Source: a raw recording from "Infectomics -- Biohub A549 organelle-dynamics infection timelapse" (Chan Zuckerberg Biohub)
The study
The archive collects 3D timelapses of live A549 human lung adenocarcinoma cells carrying fluorescent reporters, uninfected or infected with Zika or dengue virus, on a combined label-free and light-sheet microscope. This experiment has 9 uninfected fields and 45 dengue fields (MOI 5).

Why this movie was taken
It is one of the uninfected control fields (no virus or vehicle added), for comparison with infected wells; it was not chosen for any event and may be uneventful. Left panel: fluorescence, green = G3BP1 (cytosolic; gathers in stress granules), magenta = pAL40, a viral infection reporter. From general knowledge, not the record, such flavivirus sensors are anchored in the endoplasmic reticulum and move into the nucleus once cut by the viral protease. Right panel: label-free phase of the same field, one plane. 67 frames, 30 min apart, about 5 to 38 h after the other wells were infected; 0.227 µm per pixel. Fluorescence is a projection that may not span the cells' whole depth, shown with fixed contrast and gamma 0.7; the brightest parts can saturate. Bleaching, drift and focus are uncorrected. Fields of this well can overlap.

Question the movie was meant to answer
Without virus, how do the cells, the distribution of G3BP1 and the location of the infection reporter behave over these 33 h?

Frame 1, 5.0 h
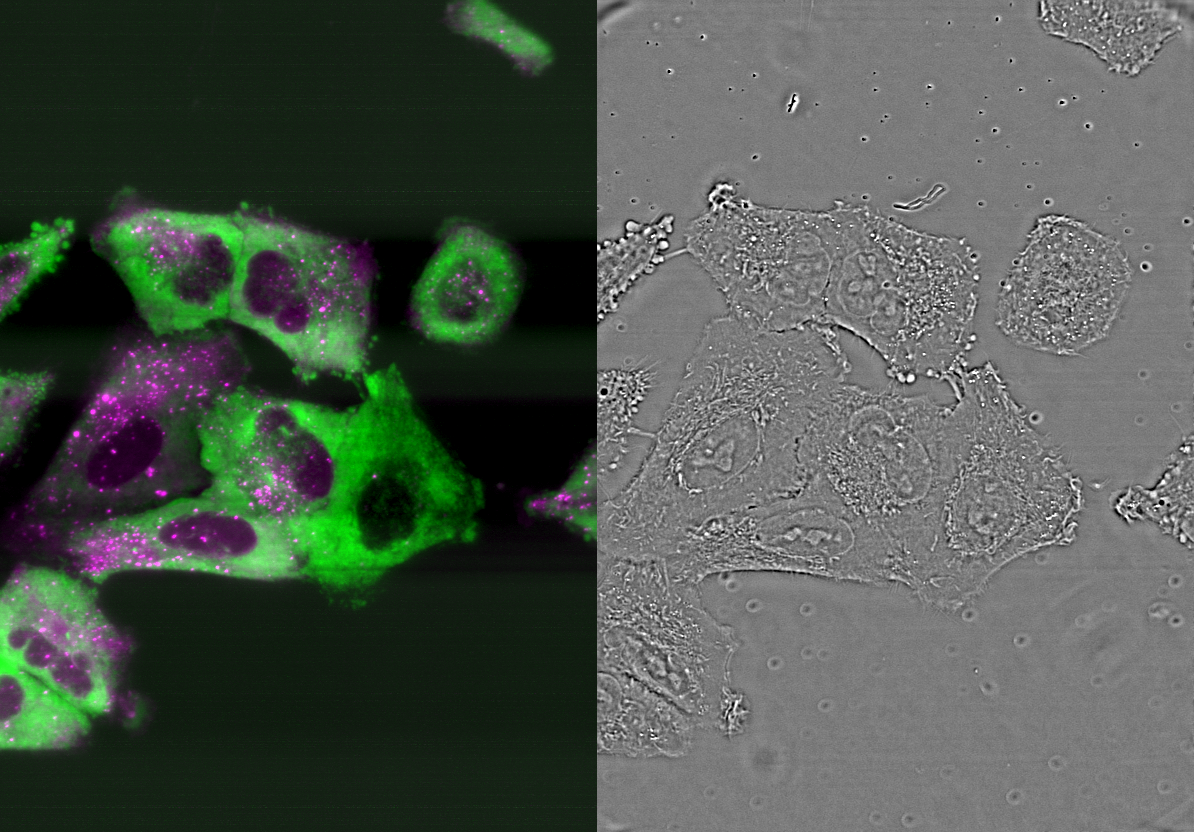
These are A549 cells, a human lung adenocarcinoma line, growing as a sparse island with open substrate around it. G3BP1 is an RNA-binding protein that normally stays dispersed in the cytosol. When stress stalls translation, mRNA released from polysomes helps it condense into stress granules [PMC10824102], a response that flaviviruses are known to interfere with. The pAL40 sensor is probably held on the ER until the viral protease cuts it, freeing a fragment to enter the nucleus, as in a published dengue reporter of that design [PMC9640912]. With no virus here, the field tests how far both reporters shift on their own.

The cells appear unstressed: G3BP1 fills the cytosol smoothly, is excluded from nuclei and forms no obvious granules. The cells are spread and in contact, with intact nuclei and nucleoli in phase. pAL40 forms a cytoplasmic haze with faint thin outlines around some nuclei, as expected of uncut reporter in the ER and nuclear envelope. It also fills many bright puncta, often clustered beside the nucleus; these could be reporter aggregates or lysosomes taking it up. Most nuclei also carry weak pAL40 signal, so uninfected cells have a nuclear baseline, though in a projection some comes from cytoplasm above or below.

Expression varies: one cell in the central group is rich in G3BP1 with almost no pAL40, while its neighbour across the group shows the reverse. Several cells have lobed or multiple nuclei, perhaps from earlier faulty divisions.

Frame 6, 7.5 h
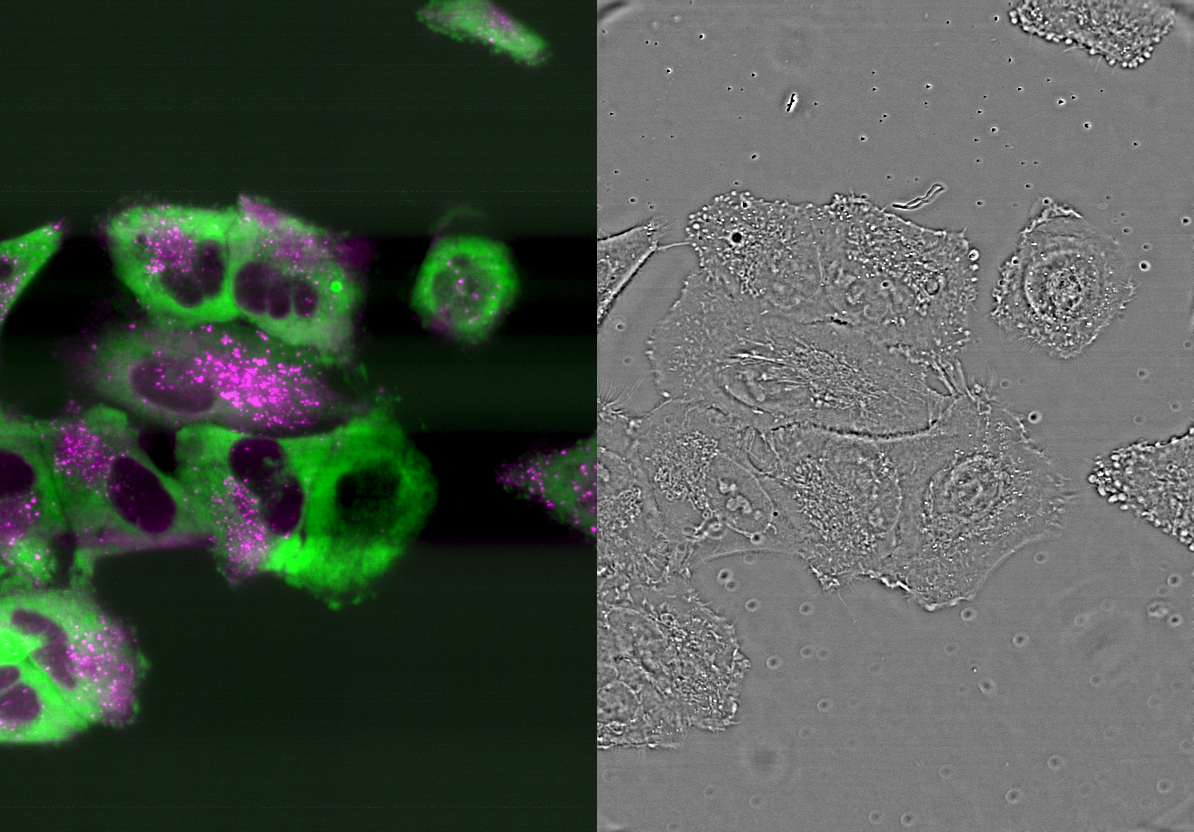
The island is closing its internal gaps by cell crawling, with no sign of stress. The pAL40-rich, G3BP1-poor cell swings from an oblique to a crosswise posture and, by about 6.5–7 h, spreads into the gap between the upper pair and the lower group. Its puncta gather on the advancing side of the nucleus. The elongated cell below also turns, its puncta shifting with it, while other cells press in from the left. This collective repositioning suggests organelles carried along microtubules, favouring the lysosome or endosome reading over inert aggregates, though it does not prove it.

pAL40 shows no sustained rise in nuclei, as expected without viral protease. G3BP1 stays diffuse; one round, bright body in the upper right-hand cell appears only at 7.5 h, and being single and large it is not a typical stress granule response. In the isolated cell, a ruffle at 6.0 h and a G3BP1-excluding vacuole at 7.0 h suggest macropinocytosis.

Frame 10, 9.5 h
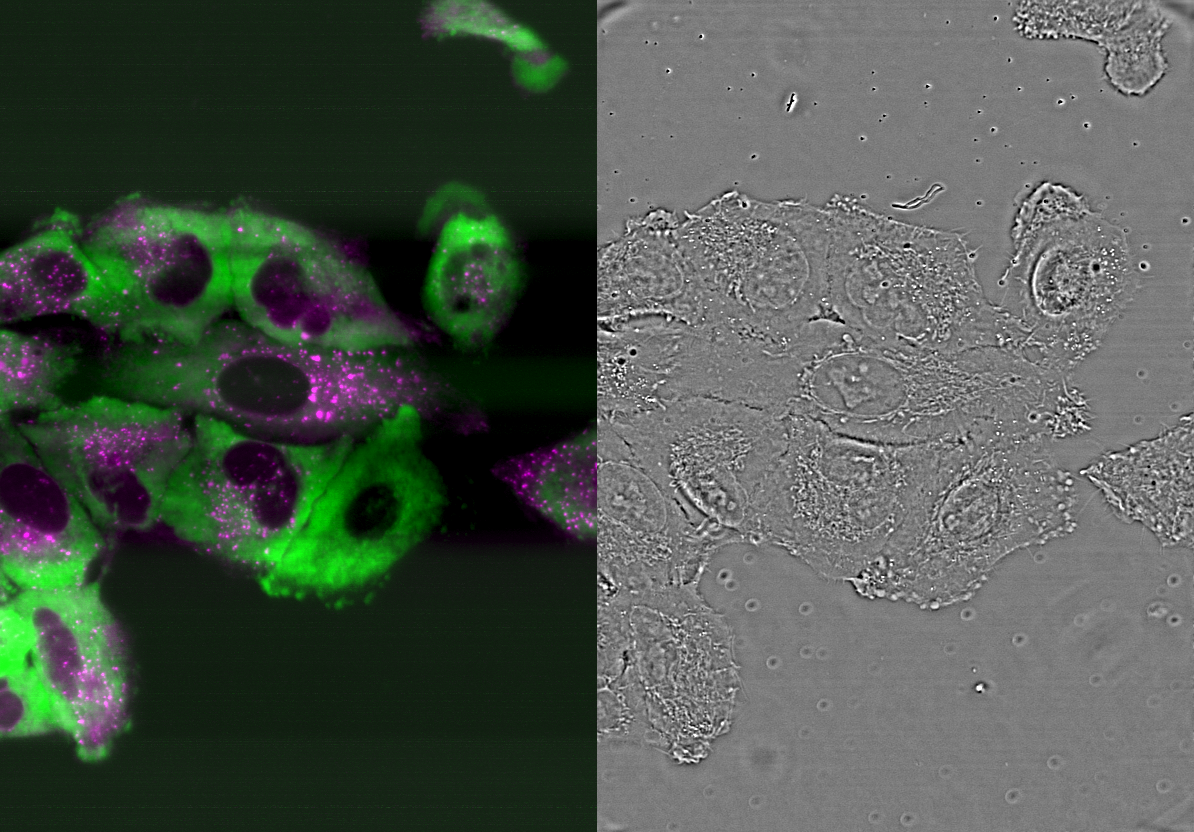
The island keeps rearranging by active migration. The pAL40-rich cell leads: its nucleus advances about one nuclear length toward open substrate, behind a thin lamella that pushes out between its neighbours and ruffles strongly at 8.0–8.5 h. Branched actin growth probably drives this front, with cytoskeletal forces moving the nucleus. Its puncta stay ahead of the nucleus but spread from a dense cluster along the cell, consistent with transport of vesicular organelles.

Behind it, a cell enters from the left, while another joins the upper pair by about 9.0 h. The left member of that pair forms clear vacuoles at its ruffling edge around 8.5 h, then largely loses them, suggesting macropinocytosis. The isolated cell ruffles again, and the cell at the top extends a G3BP1-filled protrusion.

The round G3BP1 body is already gone at 8.0 h, so it was transient; its identity remains unclear. G3BP1 is otherwise diffuse. The leading cell's nuclear pAL40 haze dims rather than rises, perhaps because flattening leaves less overlying cytoplasm, giving no sign of cleavage.

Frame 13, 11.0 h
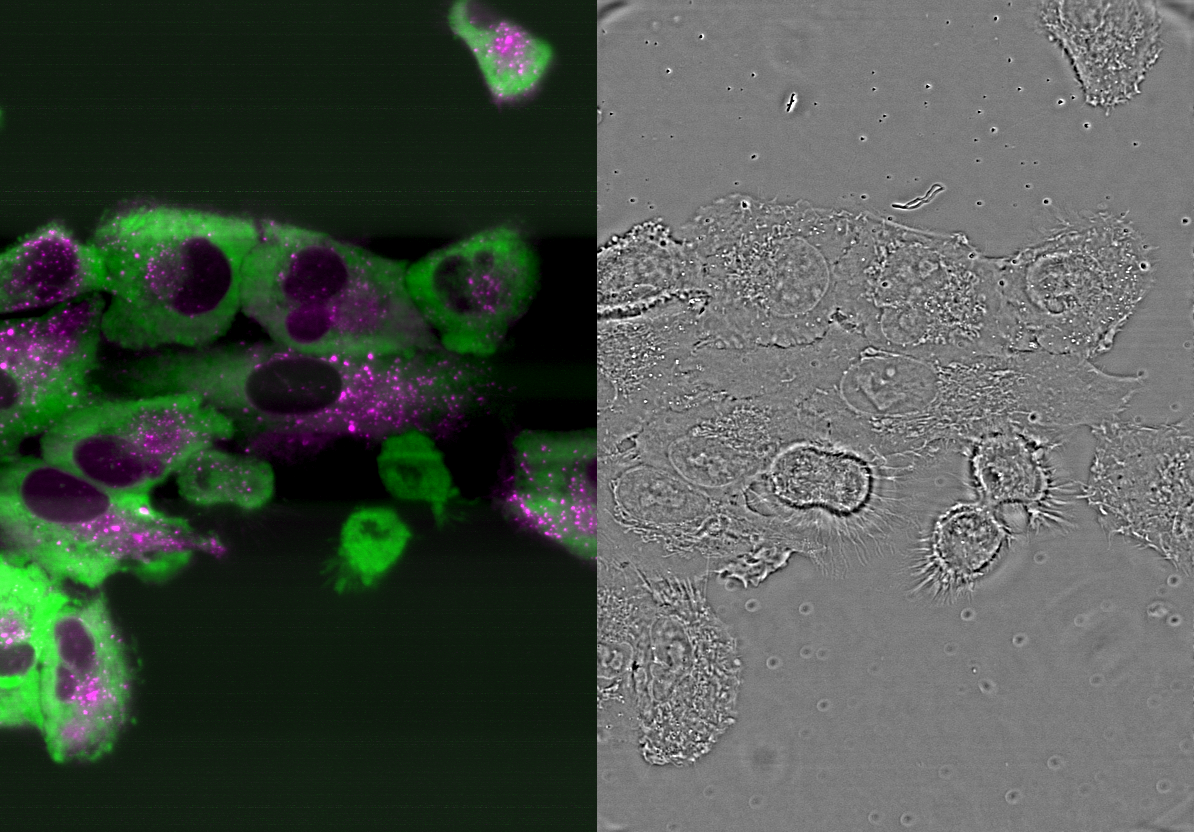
Two neighbouring cells at the island's lower edge enter mitosis. By 10.5 h both have pulled in their margins and separated, probably as focal adhesions disassemble. By 11.0 h the G3BP1-rich cell has become two small rounded daughters, so it probably passed from early mitosis through cleavage in about 30 min. Its neighbour is dumbbell-shaped, probably in anaphase or early cytokinesis. Retraction fibres still tether these rounded cells to the substrate, and in other cells such fibres guide spindle orientation and respreading. The neighbour's lobed nucleus evidently did not stop it entering division.

G3BP1 stays diffuse, without granules. Rounded cells may extend beyond the projected depth, so their dimmer signal need not mean protein loss. Nuclear envelope breakdown could mix nuclear and cytoplasmic pAL40 without any protease, a caution for reading infected fields.

Meanwhile the leading cell ruffles at 10.5 h and keeps advancing, the isolated cell joins the upper pair, and a pAL40-rich cell protrudes toward the vacated space.

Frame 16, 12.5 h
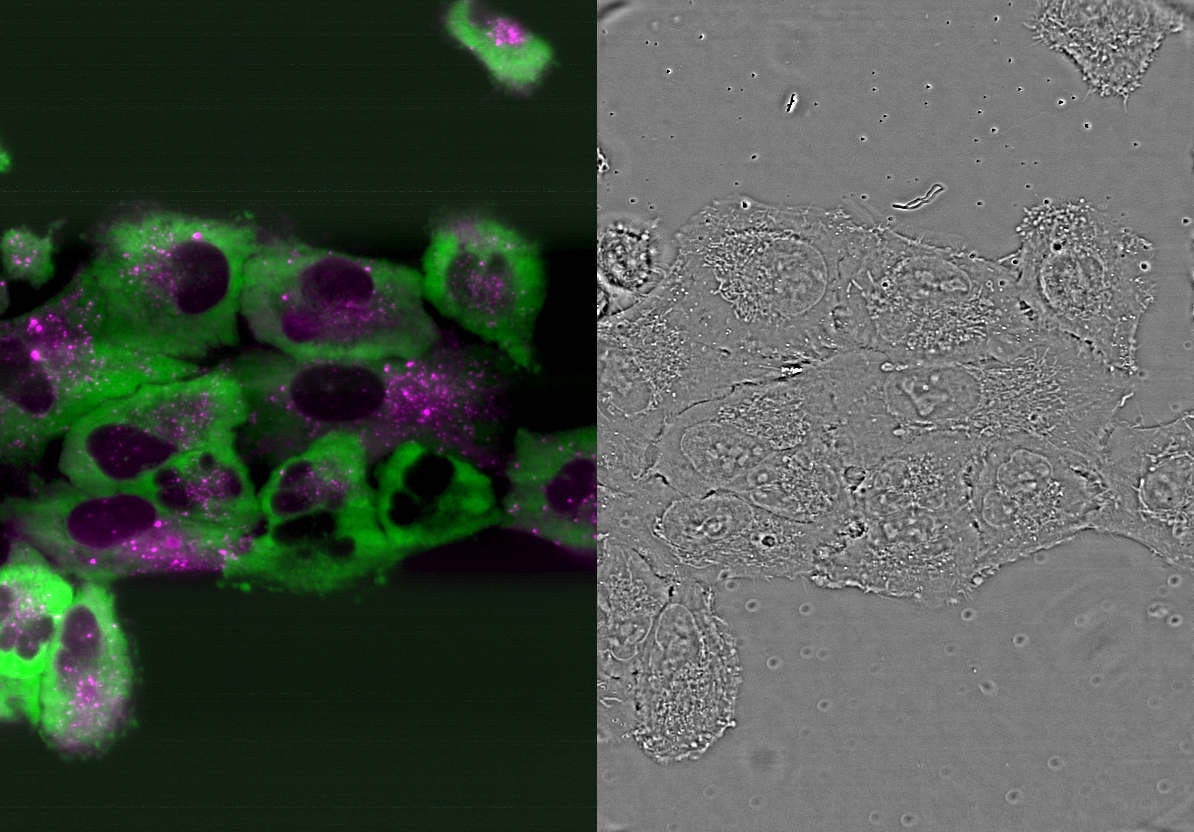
Both divisions finish quickly, and the daughters rejoin the island. The dumbbell-shaped cell does divide, and by 11.5 h all four daughters have flattened and rebuilt nuclei that exclude G3BP1. They respread over much of the ground held by their retraction fibres, consistent with guidance by retained adhesions. Gaps between the daughters then largely close by 12.5 h.

Each pair keeps its mother's reporter character: one has many pAL40 puncta in both daughters, the other is rich in G3BP1 with little pAL40, so division passes on expression differences. Their nuclei look lobed or subdivided by 12.0–12.5 h, perhaps from uneven chromosome segregation or incomplete fusion of the reforming envelopes, although vacuoles could mimic some compartments. Mitotic mixing leaves no lasting strong nuclear pAL40 signal; puncta over nuclei may lie above or below them.

G3BP1 still forms no clear granules, so rounding and respreading did not trigger a visible stress response. At the upper left, a third cell probably divides. Its G3BP1-excluding nucleus is visible at 11.5 h but gone by 12.0 h as it draws in its margin; by 12.5 h only a much smaller round body remains, and a second compact cell edge, perhaps its sister, appears at the field's border above it.

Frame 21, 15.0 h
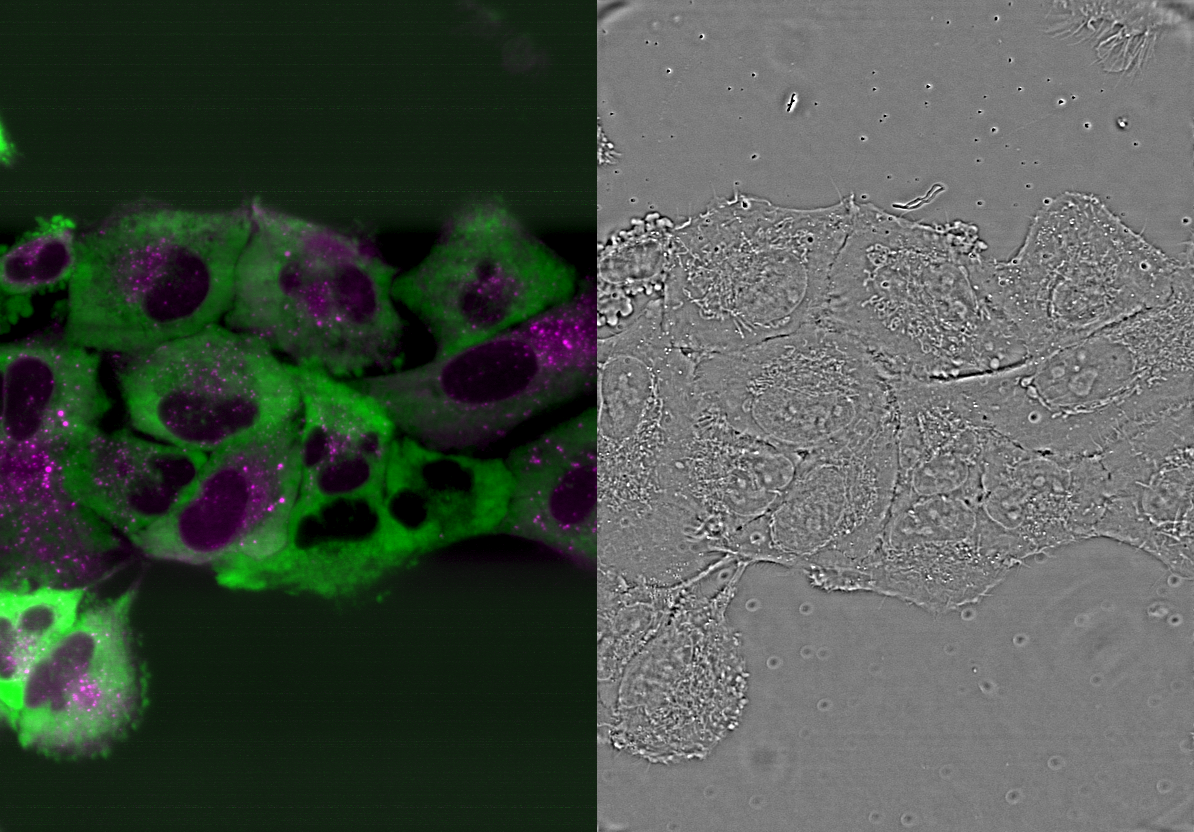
The island reshuffles as its cells crawl past one another, with no visible stress response. The leading pAL40-rich cell moves another nuclear length outward and turns beneath the right-hand upper cell, puncta still ahead of its nucleus; G3BP1-rich neighbours spread into the space behind. The left-hand pAL40-rich cell spreads toward the lower gap by 15.0 h, and its puncta shift to that side. Of the cells that divided, several still have lobed nuclei, so these shapes outlast re-formation.

The small round cell at the upper left has a nucleus again by 13.0 h and blebs persistently from 13.5 h, while a second cell blebs at the field's border just above it until about 14.5 h. A rebuilt nucleus and a likely sister favour a completed division, with strong cortical contractility delaying respreading; detachment or early stress of the small cell is less likely but not excluded.

The lower elongated cell swings upright. Its nuclear pAL40 haze rises by about half between 12.0 and 13.0–14.0 h, and its cytoplasm brightens too by 14.0 h. Without protease, this probably reflects cell thickening or overlying cytoplasm, though leakage of reporter into the nucleus is possible. G3BP1 remains diffuse. The cell at the top crawls out, trailing retraction fibres.

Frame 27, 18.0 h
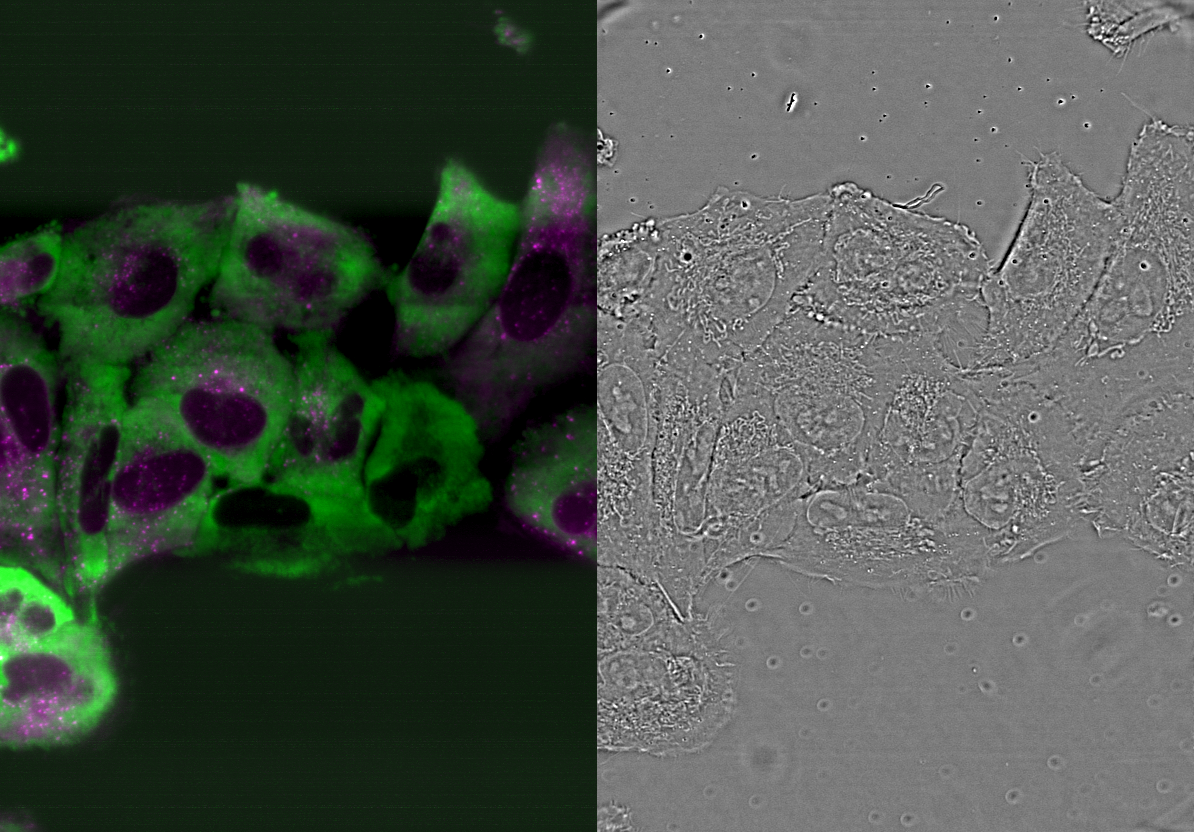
Two central cells circle each other inside the island. The one with the hazier nucleus passes beneath and around its neighbour, and by 17.5–18.0 h they have exchanged places. Adhesion between two crawling, confined cells probably turns their motion into rotation. Its nuclear pAL40 haze fades by about a third along the way while its neighbour's rises, until the two match. Such opposite drifts favour changing thickness or overlying cytoplasm over accumulating cleaved reporter.

To their left, a cell with a lobed nucleus is squeezed into a narrow column by 17.0 h, its nucleus becoming a thin rod, showing how readily crowding deforms nuclei. The lower G3BP1-rich daughter's nucleus instead smooths into an oval, so some post-mitotic lobing is reversible.

The pAL40-rich leader turns toward open substrate above, puncta still in front. The blebbing upper-left cell calms and flattens by 17.5–18.0 h, making early death unlikely and fitting a daughter that was slow to respread. G3BP1 remains diffuse, without evident granules.

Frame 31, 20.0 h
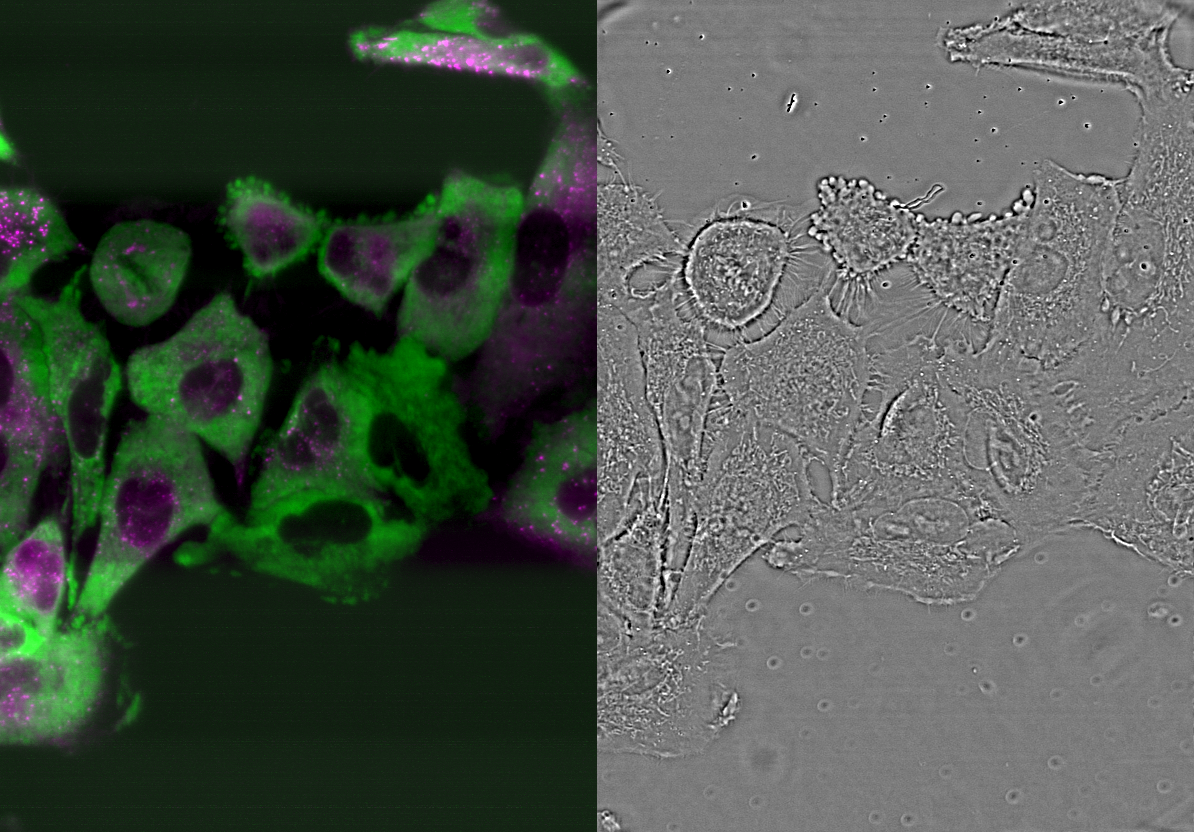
Mitosis now runs through the two upper cells in succession. The right-hand one, whose nucleus had two lobes, rounds and loses its nuclear boundary by 19.0 h, becomes two daughters by 19.5 h and has rebuilt nuclei by 20.0 h. The daughters bleb vigorously, probably because cortical contractility stays high while they reattach. Its left neighbour is rounded at 20.0 h, with a narrow G3BP1-excluding bar that is probably the metaphase plate. pAL40 puncta flank the bar on both sides, as expected if vesicles gather around the spindle poles.

The new nuclei carry a clear pAL40 haze without any virus. Mixing during mitosis may have trapped reporter there, although the daughters' thickness could contribute, so whether it fades matters.

The small, formerly blebbing upper-left cell appears to stream down the island's left side, covering about 55 µm between 19.0 and 20.0 h. That is fast enough between frames that its identity is likely rather than certain, but it supports recovery; its nucleus looks hazier once it is squeezed. Gaps open as cells round up and neighbours pull back, while puncta-rich cells enter from above and the upper left. G3BP1 remains diffuse, merely filling the blebs.

